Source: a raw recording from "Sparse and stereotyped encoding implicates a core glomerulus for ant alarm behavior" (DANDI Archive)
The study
The authors image odour-evoked calcium signals in the antennal lobe, the brain's first smell centre, of living clonal raider ants (Ooceraea biroi), giving alarm pheromones, general odorants or paraffin oil (control). They ask how alarm pheromones are represented across glomeruli and how alike this is between individuals.

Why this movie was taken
It is one of many recordings in the unilateral alarm pheromone set, not chosen for its content. A worker aged 97-104 days (ObirOrco-QF2, 15xQUAS-GCaMP6s, ie1-DsRed) received 48% 6-methyl-5-hepten-2-one from 2.3 to 7.3 s. GCaMP6s in olfactory sensory neuron axons brightens as calcium rises. Right antennal lobe; up is lateral, right anterior, though the picture may be rotated or mirrored. Left: fluorescence, dim planes brightened. Right: largest dF/F rise over the first two volumes, black 0% or less to white +150%; falls are not shown. Two-photon maximum projection of 8 of 33 planes, 35-140 µm deep, 15 µm apart; 0.385 µm per pixel. 40 frames, one volume in three, about 3.6 s apart, 0-141.5 s, so very few fall within the odour. Sideways shifts were cancelled; depth drift and bleaching were not. Movement or drift can cause speckle, patches or bright edges at right.

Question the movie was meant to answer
Does calcium in the antennal lobe change around or after the odour, and if so where, when and for how long?

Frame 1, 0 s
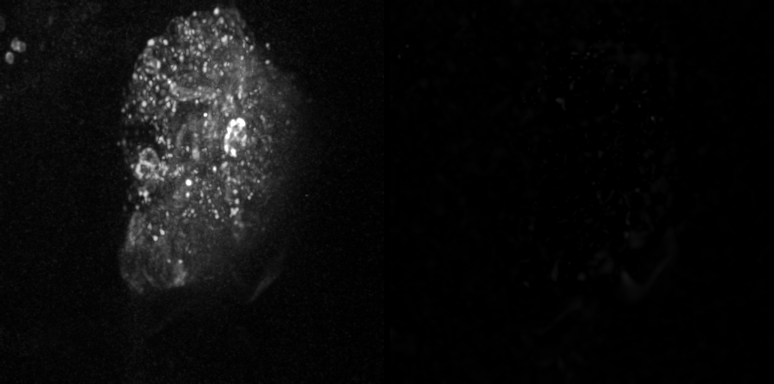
The antennal lobe is at rest, and its resting GCaMP6s signal outlines where olfactory sensory neurons deliver their messages. These neurons detect odours in the antenna and send axons through the antennal nerve into the lobe. In insects generally, axons from neurons sharing a receptor converge on one glomerulus, where they release transmitter onto local interneurons and projection neurons that carry the message onward. Ants have several hundred glomeruli, a capacity linked to their chemical communication.

Here the axons fill a compact lobe. A few glomeruli show bright rims around dimmer cores, which fits terminals concentrated in the outer shell, as known in ants and bees. The many bright specks are probably swollen axon varicosities, or clumped indicator or autofluorescent granules in this old worker, so resting brightness alone does not mean activity.

In 2.3 s, 6-methyl-5-hepten-2-one will reach the antenna. If its receptors respond, spikes should open calcium channels in the terminals and brighten particular glomeruli. The dF/F map is almost empty, but this volume helps define the baseline, so that is expected and does not rule out steady spontaneous firing.

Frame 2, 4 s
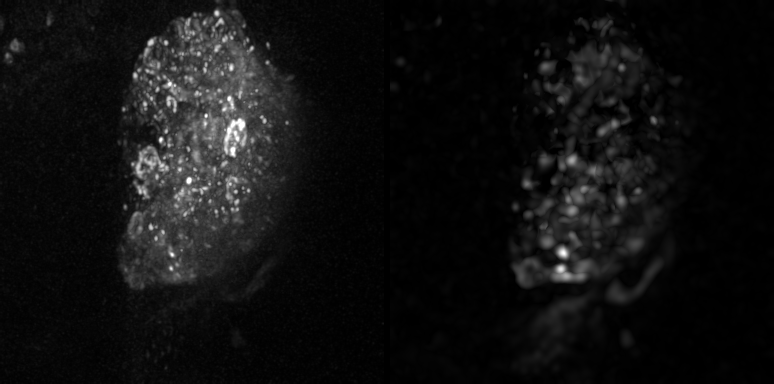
The odour has now been on the antenna for just over a second, which may be barely long enough for calcium to show: in another study using this indicator line, roughly the first second of odour was still counted as baseline (PMC11265976). The brain also appears to have shifted in depth. Many varicosities have been replaced by others, the rimmed glomeruli show altered outlines, the end of the lobe presumed medial looks squarer, and a streak and dotted tissue have come into view beyond it, beside an oblique strand already present at 0 s. The dF/F rise follows this pattern: it is scattered across the lobe and extends onto those strands, and its strongest spots, near the medial end, coincide with newly visible specks.

A diffuse rise also covers the medial neuropil, which is about 10% brighter than at 0 s. Many receptor types firing together could do this, but so could neuropil sliding into the sampled planes; if it is odour-driven it should hold or grow while the odour lasts. Muscle contraction or haemolymph pressure could have moved the brain, perhaps as the ant reacted to the alarm pheromone, though spontaneous movement is equally possible.

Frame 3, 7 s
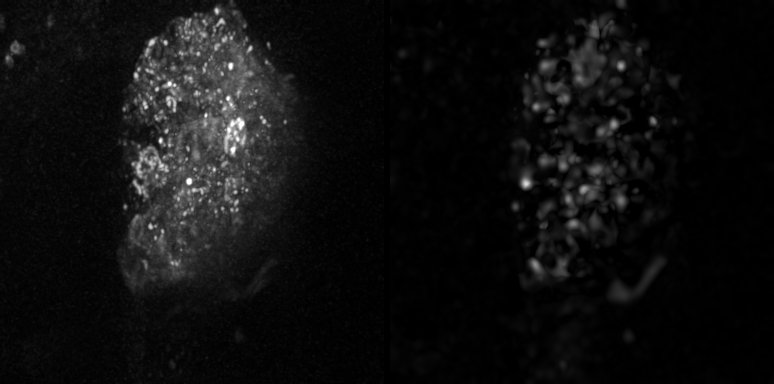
Olfactory sensory neurons have now had almost five seconds of odour, yet their axons show no clear glomerulus-by-glomerulus calcium response, and the brain still seems to be moving in depth. The strong dF/F spots at the presumed medial end have vanished along with the specks beneath them, that end has lost its square edge, and the streak and dotted tissue beyond it have dimmed, though the oblique strand remains. The diffuse rise over the medial neuropil also collapsed, from about 22% to 8%, while the odour was still on, which argues against a building sensory response there. A new spot beside the posterior rimmed glomerulus is smaller than a glomerulus, so it more likely reflects a varicosity moving into a sampled plane than a whole axon population firing.

Many other spots persist, so the tissue has not simply returned to its baseline position. One broader patch near the lateral end has grown from about 25% to 31%. Its diffuse, roughly glomerular size makes it the best candidate for receptor-driven calcium entry, though displacement could also explain it. If odour-driven, it should probably decay over the seconds after the odour stops, while the speckle persists.

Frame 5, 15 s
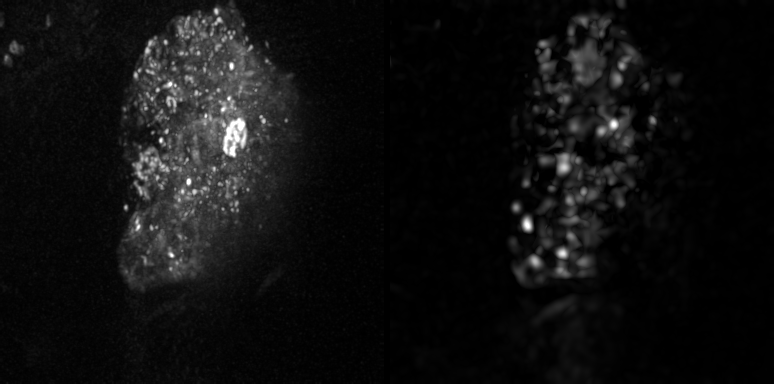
The antennal lobe is still shifting in depth eight seconds after the odour ended, but two broad rises outlast the movement. The lateral patch reached about 44% by 11 s, within the time window used to measure odour responses in a similar ant experiment (PMC11265976), and has faded little at 15 s. GCaMP6s alone should decay within a few seconds, so lingering odour or continued firing would be needed; a lasting displacement could also explain it.

The anterior rimmed glomerulus has brightened by about a quarter since 7 s, its fragments joining into a nearly complete outline, and its median dF/F has climbed from about 9% to 29%. That could be its axons firing late, but it barely responded during the odour and the strongest spot lies toward its edge, so a better-sampled rim remains likely. The sharpest new rise is a speck about 2 µm wide on the posterior side of the medial lobe, dark at 11 s: either one varicosity loading calcium or one moving into view. Movement is clear medially: the end is square again, as at 4 s, compact spots have reappeared there, and a band along the lobe's margin came and went.

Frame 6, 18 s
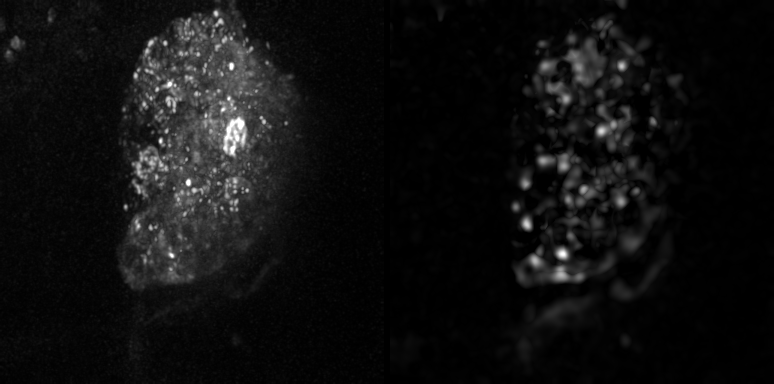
The brain has shifted again, most visibly along the lobe's medial and anteromedial border. A band of dF/F has returned along the medial margin and now curves toward the anterior side, while separate strands beyond the lobe have brightened with it. Those strands could be sheath, tracheal or nerve tissue. Olfactory axons in one glomerulus would not be expected to light up a continuous edge together with structures outside the neuropil, so tissue moving into the sampled planes explains this better than a late odour response.

The broad lateral patch has barely changed since 15 s, nearly 11 s after the odour ended. A brief calcium transient should have decayed by now, so this persistence weakens the case for one, leaving sustained axon firing, perhaps to lingering odour, or a lasting displacement. The anterior rimmed glomerulus keeps its nearly complete outline without brightening further, and several compact medial and posterior spots stay in place, so part of the displacement is holding while the border moves.

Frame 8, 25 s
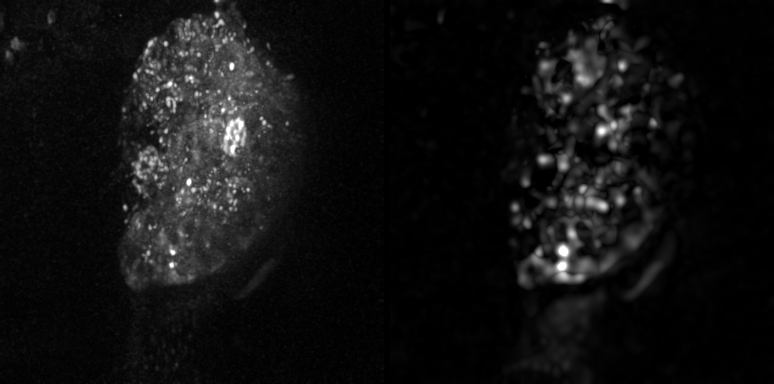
The brain is still moving in depth about 18 s after the odour ended, and the lateral patch now seems to follow that movement. It fell from about 38% to 29% at 22 s and recovered to 39% by 25 s, while the medial spots and the strand outside the lobe also weakened and returned. Olfactory axons clearing a calcium load should decay steadily, so this shared dip and recovery favours displacement over a lasting odour response, though renewed firing cannot be excluded. The small speck that flared posteriorly at 15 s has behaved differently, fading at every step to about half; it could be one varicosity clearing calcium, or one slowly leaving its plane.

Two compact spots at the medial end are now the strongest dF/F rises. Each sits on a bright speck much smaller than a glomerulus, and the same specks were lit at 4 s and gone at 7 s, so varicosities or granules entering a sampled plane explain them better than a receptor population firing. The lobe's anteromedial edge has sharpened into a continuous curve, and faint dotted tissue has appeared beyond the medial end. The anterior rimmed glomerulus has kept a rise of 20-30% across about half its area since 15 s. It is uneven but sustained, so late firing there stays open alongside better sampling of its rim.

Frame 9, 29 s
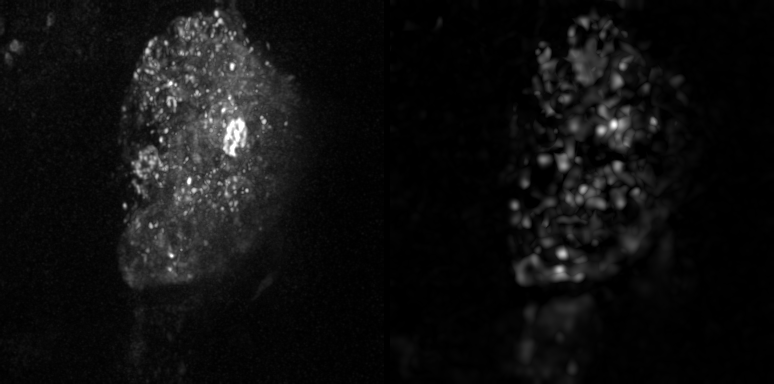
The brain has shifted in depth again about 22 s after the odour ended, and most of the dF/F rises that built up by 25 s have weakened together. The two medial spots dimmed along with the specks beneath them, the anteromedial band faded and its sharp edge blurred, and the strand outside the lobe shortened. The lateral patch fell with them, which further favours displacement over calcium slowly clearing from one receptor's axons. Beyond the medial end, dotted tissue has given way to fainter streaks, as expected if a different depth is now sampled.

The anterior rimmed glomerulus did the opposite: its rim is brighter and fuller, and its median dF/F has reached about 38%, above 30% over two-thirds of its area and clearly higher than its surroundings. This is the most glomerulus-wide rise so far, so late firing of its axons is a real possibility. However, it is uneven, brightest at a speck near the rim, grew in the same step as the shift, and peaks more than 20 s after a five-second odour, so better sampling of the rim is at least as likely. A steady decay while its surroundings keep moving would favour calcium.

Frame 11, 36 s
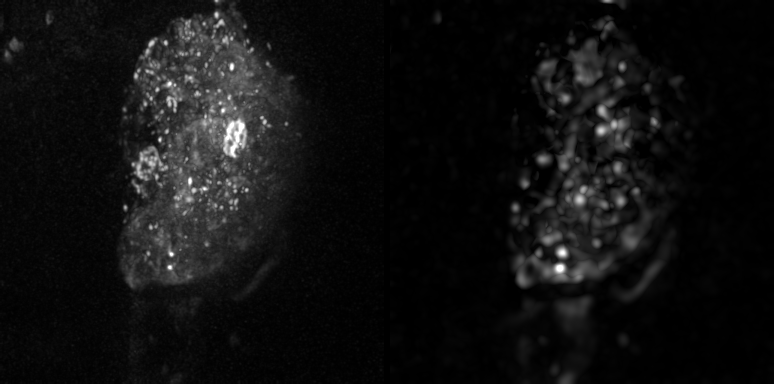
The brain has swung back toward the depth it held at 25 s, and there is still no odour-locked calcium response nearly 29 s after the odour ended. The strand outside the lobe strengthened first, by 33 s. By 36 s the two medial spots had brightened again over their specks, and the anteromedial band had refilled. A structure outside the neuropil reappearing before the axon varicosities fits tissue sliding into the sampled planes, not sensory neurons firing.

The displacement is not uniform. The posterior rimmed glomerulus now shows a fuller ring, and faint linear dF/F bands cross the lateral and central lobe, perhaps axon bundles or glomerular borders moving into view. The anterior rimmed glomerulus slipped to about 26% at 33 s and recovered to 32% by 36 s, in step with the medial signals. Axons clearing calcium should fall without rebounding, so this favours changing sampling, although repeated firing remains possible. The lateral patch persists with little change, leaving sustained activity there possible but unsupported.

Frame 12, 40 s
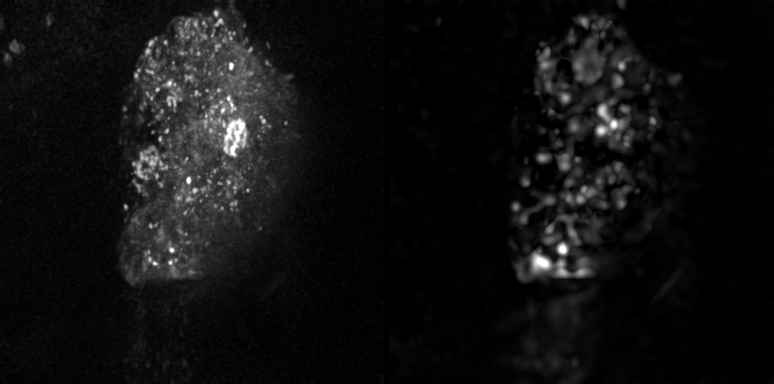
The brain has moved again about 32 s after the odour ended, and different parts of the lobe are shifting differently. The anteromedial band has almost vanished and its edge has dissolved, while the strand beyond it has nearly left view. At the same time the medial end has become squarer, with a bright dF/F line along its border, and dotted tissue has returned beyond it. One border leaving the sampled planes while another sharpens suggests tilting or bending, not a simple rise or fall.

Of the two medial spots, the one nearer the margin has faded and the other remains. A stronger, wider patch has appeared posterior to them, over newly visible specks. Synchronous firing of local axons is possible, but a cluster of varicosities moving into view explains the new specks better.

The lateral patch strengthened slightly despite the anteromedial loss, so it does not follow every movement; uneven displacement or sustained activity could explain this. The anterior rimmed glomerulus keeps a rise of about 32% while the spots beside it intensify, so it has now stayed raised for some 25 s, far longer than a brief calcium transient should last.

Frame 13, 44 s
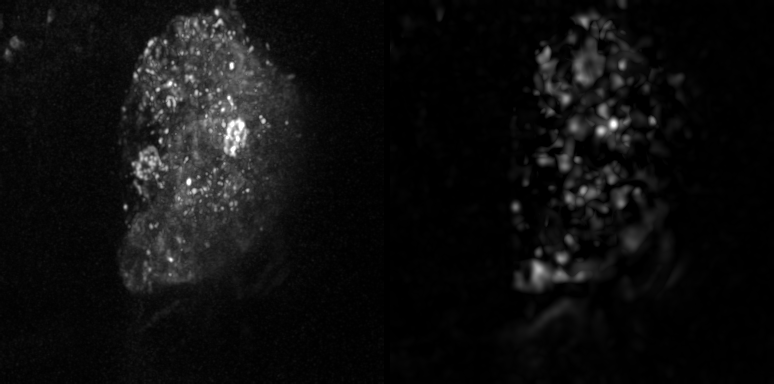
The brain has moved in depth again about 36 s after the odour ended, and the medial patch that strengthened at 40 s is already weakening. Most of its specks have dropped out of view as its dF/F fell, and the neighbouring medial spot dimmed too. Calcium clearing from axons that had fired together could dim them at this speed, but it would not replace the dotted tissue beyond the lobe with an oblique streak, so varicosities leaving the sampled planes explain the change better.

The anteromedial side moved the opposite way: a faint, diffuse dF/F patch about the size of a glomerulus has appeared there, along with several curved strands outside the lobe. Because non-neuropil structures arrived with it, and a patch had been at the same place at 36 s, it is a poor candidate for late receptor firing, and the opposing changes again suggest tilting or bending.

The anterior rimmed glomerulus has lost about a third of its dF/F in this one step, from 32% to 21%, as its rim dimmed. Calcium could be clearing from its axons, but the drop comes with the largest rearrangement of the medial lobe since 4 s, so sampling may again be the cause. The lateral patch changed little.

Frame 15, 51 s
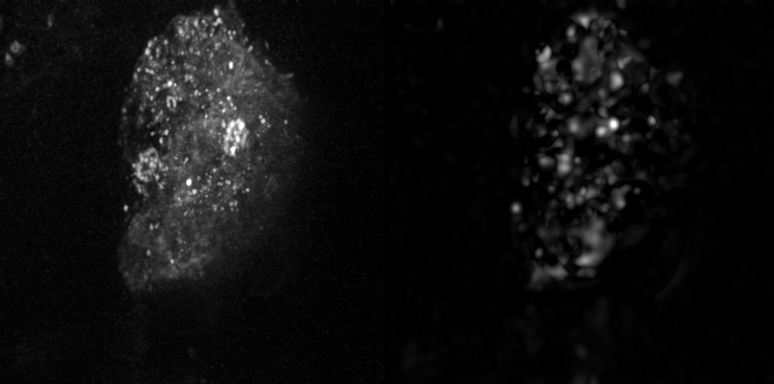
The brain held nearly still until about 47 s, then shifted abruptly by 51 s, about 44 s after the odour ended. Within that single step, the square medial edge broke up, the anteromedial patch disappeared and the strands outside the lobe nearly left view. Losing axon-rich neuropil and outside tissue together fits another change in the sampled depth.

A broad, uneven dF/F patch has appeared just inside the medial end, over neuropil that now looks diffusely brighter. Its size could accommodate one or more glomeruli, so sensory axons firing spontaneously or to lingering odour cannot be excluded. However, it arrived exactly with the shift, resembles no single rounded glomerulus and is brightest against the moving border, so neuropil sliding into the planes is more likely.

The lateral patch has become more irregular, which again weakens the case for sustained firing there. The anterior rimmed glomerulus has dimmed and its rim looks more broken, supporting the view that its earlier brightening reflected sampling.

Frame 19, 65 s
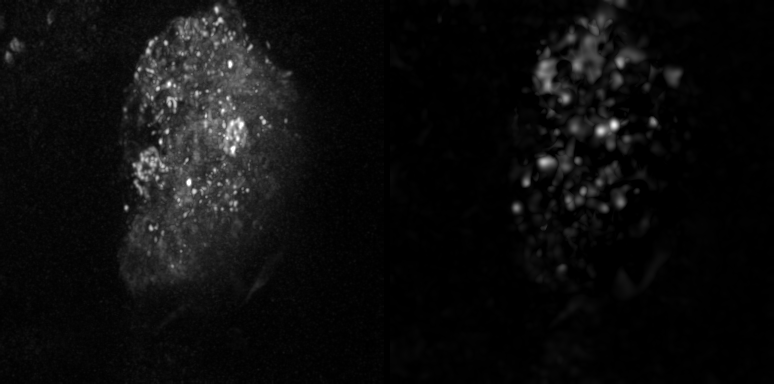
The brain is still shifting about 58 s after the odour ended, and the lateral patch has now failed a clear test. It sank to about 16% at 58 s, less than half its usual level, and was back to 35% by 62 s. The rise on the anterior part of the posterior rimmed glomerulus, at the other side of the lobe, vanished and returned in the same frames, reaching its strongest yet at 65 s. Two separate groups of axons could in principle pause and refire together, but one movement carrying both out of the sampled planes and back is far more likely than sustained receptor activity.

The broad medial patch lost much of its dF/F by 54 s, lingered unevenly to 62 s and was nearly gone by 65 s, while an oblique strand outside the lobe emerged from 58 s. A late burst of firing could fade over this time, but the stop-start decline and the arrival of outside tissue favour neuropil leaving the sampled planes. A second broad patch has appeared posterolaterally at 65 s, next to the lateral one, again within a single step and long after the odour.

The anterior rimmed glomerulus has dimmed and its dF/F is down to about 11%, so its slow rise is essentially over by about a minute.

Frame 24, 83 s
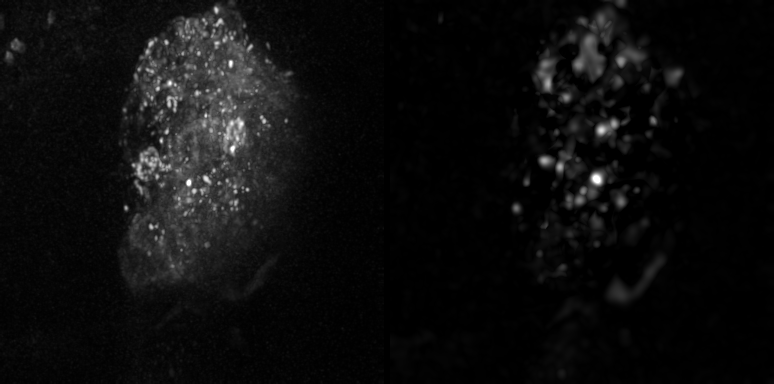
The brain keeps moving between recurring positions about 76 s after the odour ended, with still no whole-glomerulus calcium response. Rises spread through the medial neuropil at 69 s. An anteromedial patch then appeared at 73 s, nearly vanished at 76 s, returned more faintly by 80 s and was gone at 83 s. Repeated bursts in local axons could do this, but the patch came and went with the medial border, so tissue crossing the sampled planes is more likely.

The strongest dF/F rise is new at 83 s, a compact spot in the central-medial lobe over a newly visible speck. It is far smaller than a glomerulus and coincides with a strand emerging outside the lobe, which favours a varicosity or granule entering view, although calcium entry into one varicosity remains possible.

The rise on the posterior rimmed glomerulus dimmed at 69 s, recovered by 80 s and weakened again, supporting displacement there. The lateral patch persists without clear decay.

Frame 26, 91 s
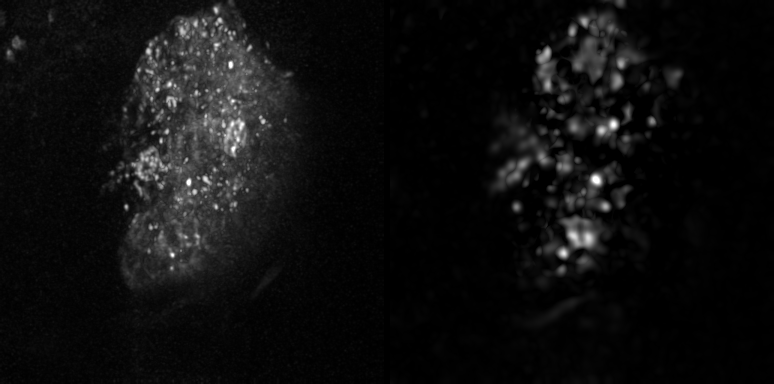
The antennal lobe has moved into a position not seen before, about 84 s after the odour ended, exposing axon-bearing tissue beyond its posterior border. A fringe of fine specks appeared beside the posterior rimmed glomerulus by 87 s and filled out by 91 s, while that glomerulus's ring loosened into a cluster and its compact dF/F rise faded. The fringe may be axons or terminals from a neighbouring level. Its dF/F is probably exaggerated because this area was nearly dark at baseline.

A roughly glomerulus-sized medial patch rose over the same two steps. Local sensory axons could be firing together, but the patch is split, lies over newly visible specks and grew as one outside strand gave way to another, so tissue entering the sampled planes is more likely.

The central-medial spot has stayed strong for about 7 s, favouring a varicosity or granule held in view over a brief calcium transient. The lateral patch persists but has changed shape, again without a clear decay.

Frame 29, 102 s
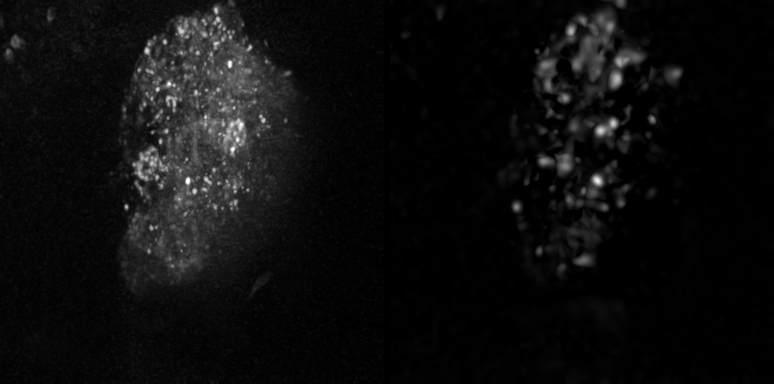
The antennal lobe is leaving the position it reached at 91 s, and its medial and posterior parts do so at different speeds. The medial patch collapsed within one step, by 94 s, and has not recovered. Calcium could clear from axons that fast, but the specks beneath it also gave way to diffuse neuropil as the curved strand outside the lobe disappeared, so varicosities leaving the sampled planes explain it better.

The posterior fringe faded gradually and was nearly gone by 102 s, while the rimmed glomerulus beside it regained a more compact outline and a thin margin sharpened lateral to it. A slow calcium decay could dim the fringe, but would not restore that outline or margin; the tissue probably slid back out of view.

The central-medial spot has now lasted about 19 s with only slight dimming, further favouring a varicosity or granule held in view, though sustained calcium remains possible. The lateral patch persists almost unchanged through these shifts, still without a decay that would tie it to the odour.

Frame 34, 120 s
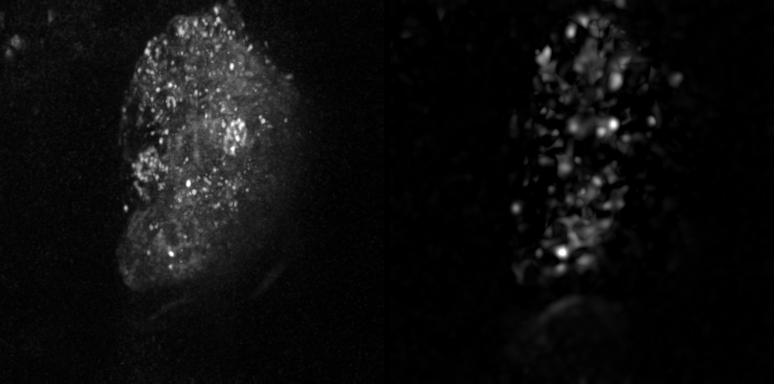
The brain is stepping back and forth between recurring depths about 113 s after the odour ended, and the axons still show no whole-glomerulus response. The posterior rimmed glomerulus lost its partial rise by 105 s, partly regained it at 116 s and began losing it again by 120 s. The lateral patch fell with it, from about 38% to 25% between 105 and 112 s, and came back at 116 s. A spot beside the anterior rimmed glomerulus did the reverse. The oblique outside strand had vanished by 105 s and was back by 116 s, so tissue crossing the sampled planes explains these linked changes better than alternating receptor firing.

The central-medial spot has been weakening slowly since 94 s and by 116 s is at about half its height, with little regard to the movements around it. Slow calcium clearance from one varicosity, or a varicosity drifting gradually out of its plane, would both fit; a whole glomerulus is not involved.

At 120 s the strongest rise is a medial spot over a sharpened speck, at the same place as the spot that came and went at 4 s, 25 s and 40 s. It returned with a second strand and a curved band beyond the lobe, again favouring displacement.

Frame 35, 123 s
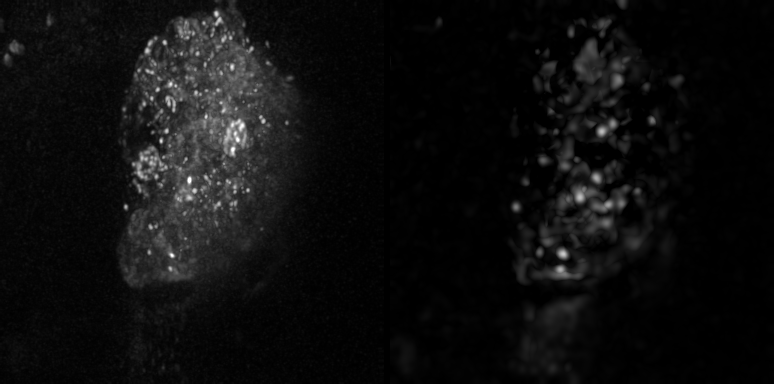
The brain has snapped back within one step to a position much like that at 29-33 s, about 116 s after the odour ended, so recurring displacement still explains these signals better than sensory-axon firing. The medial end is square again with a dF/F line along its border, and dotted tissue has replaced the strands and curved band beyond it. The returned medial spot dimmed but stayed in place as its partner at the border strengthened, the same pair that was lit at 25 s, as expected if varicosities or granules are crossing the sampled planes.

Several compact rises have appeared together in the central-medial lobe, the strongest over newly visible specks. Local axons could be firing together, but these rises are separate, do not fill a glomerulus and arrived with the shift. Beside the anterior rimmed glomerulus, the strongest spot and a broader patch weakened while a neighbouring spot held, so its axons are not brightening as a unit. The lateral patch persists with a clearer outline, still without decay.

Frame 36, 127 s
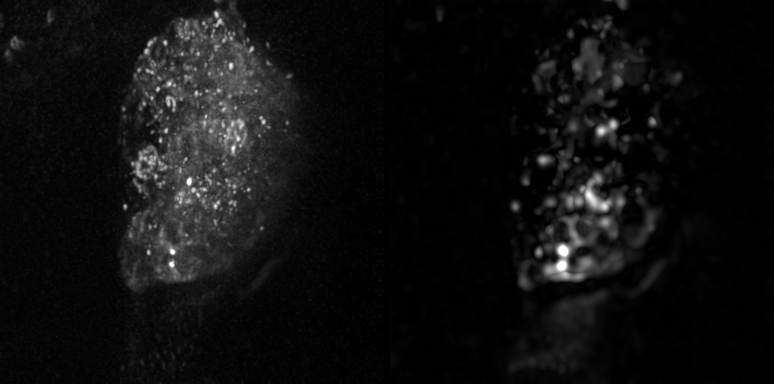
About 119 s after the odour ended, the medial lobe has moved back into almost the same arrangement it had at 25 s, and again carries some of the strongest dF/F rises of the recording. The same two medial spots have saturated over the same specks, and the separate central-medial rises have given way to a bright crescent. Between them, dF/F forms a net around darker, rounded cores, perhaps the axon-rich shells of several neighbouring glomeruli.

Because olfactory terminals can concentrate in the shell, firing could also produce rings, so local calcium entry cannot be excluded. However, an oblique strand outside the lobe emerged in the same step, a curved band filled in along the anteromedial margin, and more dotted tissue appeared beyond the medial end, all of which were also present at 25 s. Shells and varicosities sliding into the sampled planes explain all of these together, and the close return to an earlier state points to the brain revisiting a position.

The anterior rimmed glomerulus dimmed and its rim broke up, while the posterior one regained its partial rise, again suggesting uneven displacement. The lateral patch persists with little change.

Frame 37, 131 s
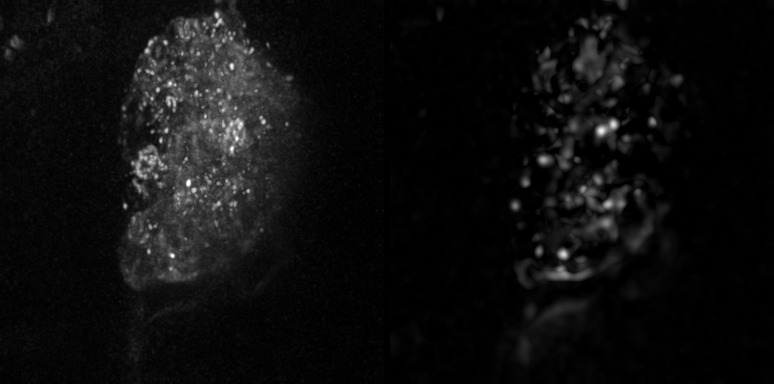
The brain is sliding out of the position it reached at 127 s, about 124 s after the odour ended, and most of the medial dF/F rise has collapsed within one step. The net around dark cores has largely disappeared, the bright crescent has broken into small spots, and both saturated medial spots have dimmed, the one nearer the border losing most of its speck.

Calcium could clear from sensory terminals in under 4 s, so brief firing in those shells is not excluded. However, outside the lobe the dotted tissue has given way to a curved strand and the oblique strand has faded, which calcium clearance would not explain; shells and varicosities leaving the sampled planes would.

The border line and anteromedial band partly remain, so the medial lobe is not moving as one block. The anterior rimmed glomerulus has brightened slightly without a matching whole-glomerulus dF/F rise, suggesting better sampling of its rim. The lateral patch is unchanged.

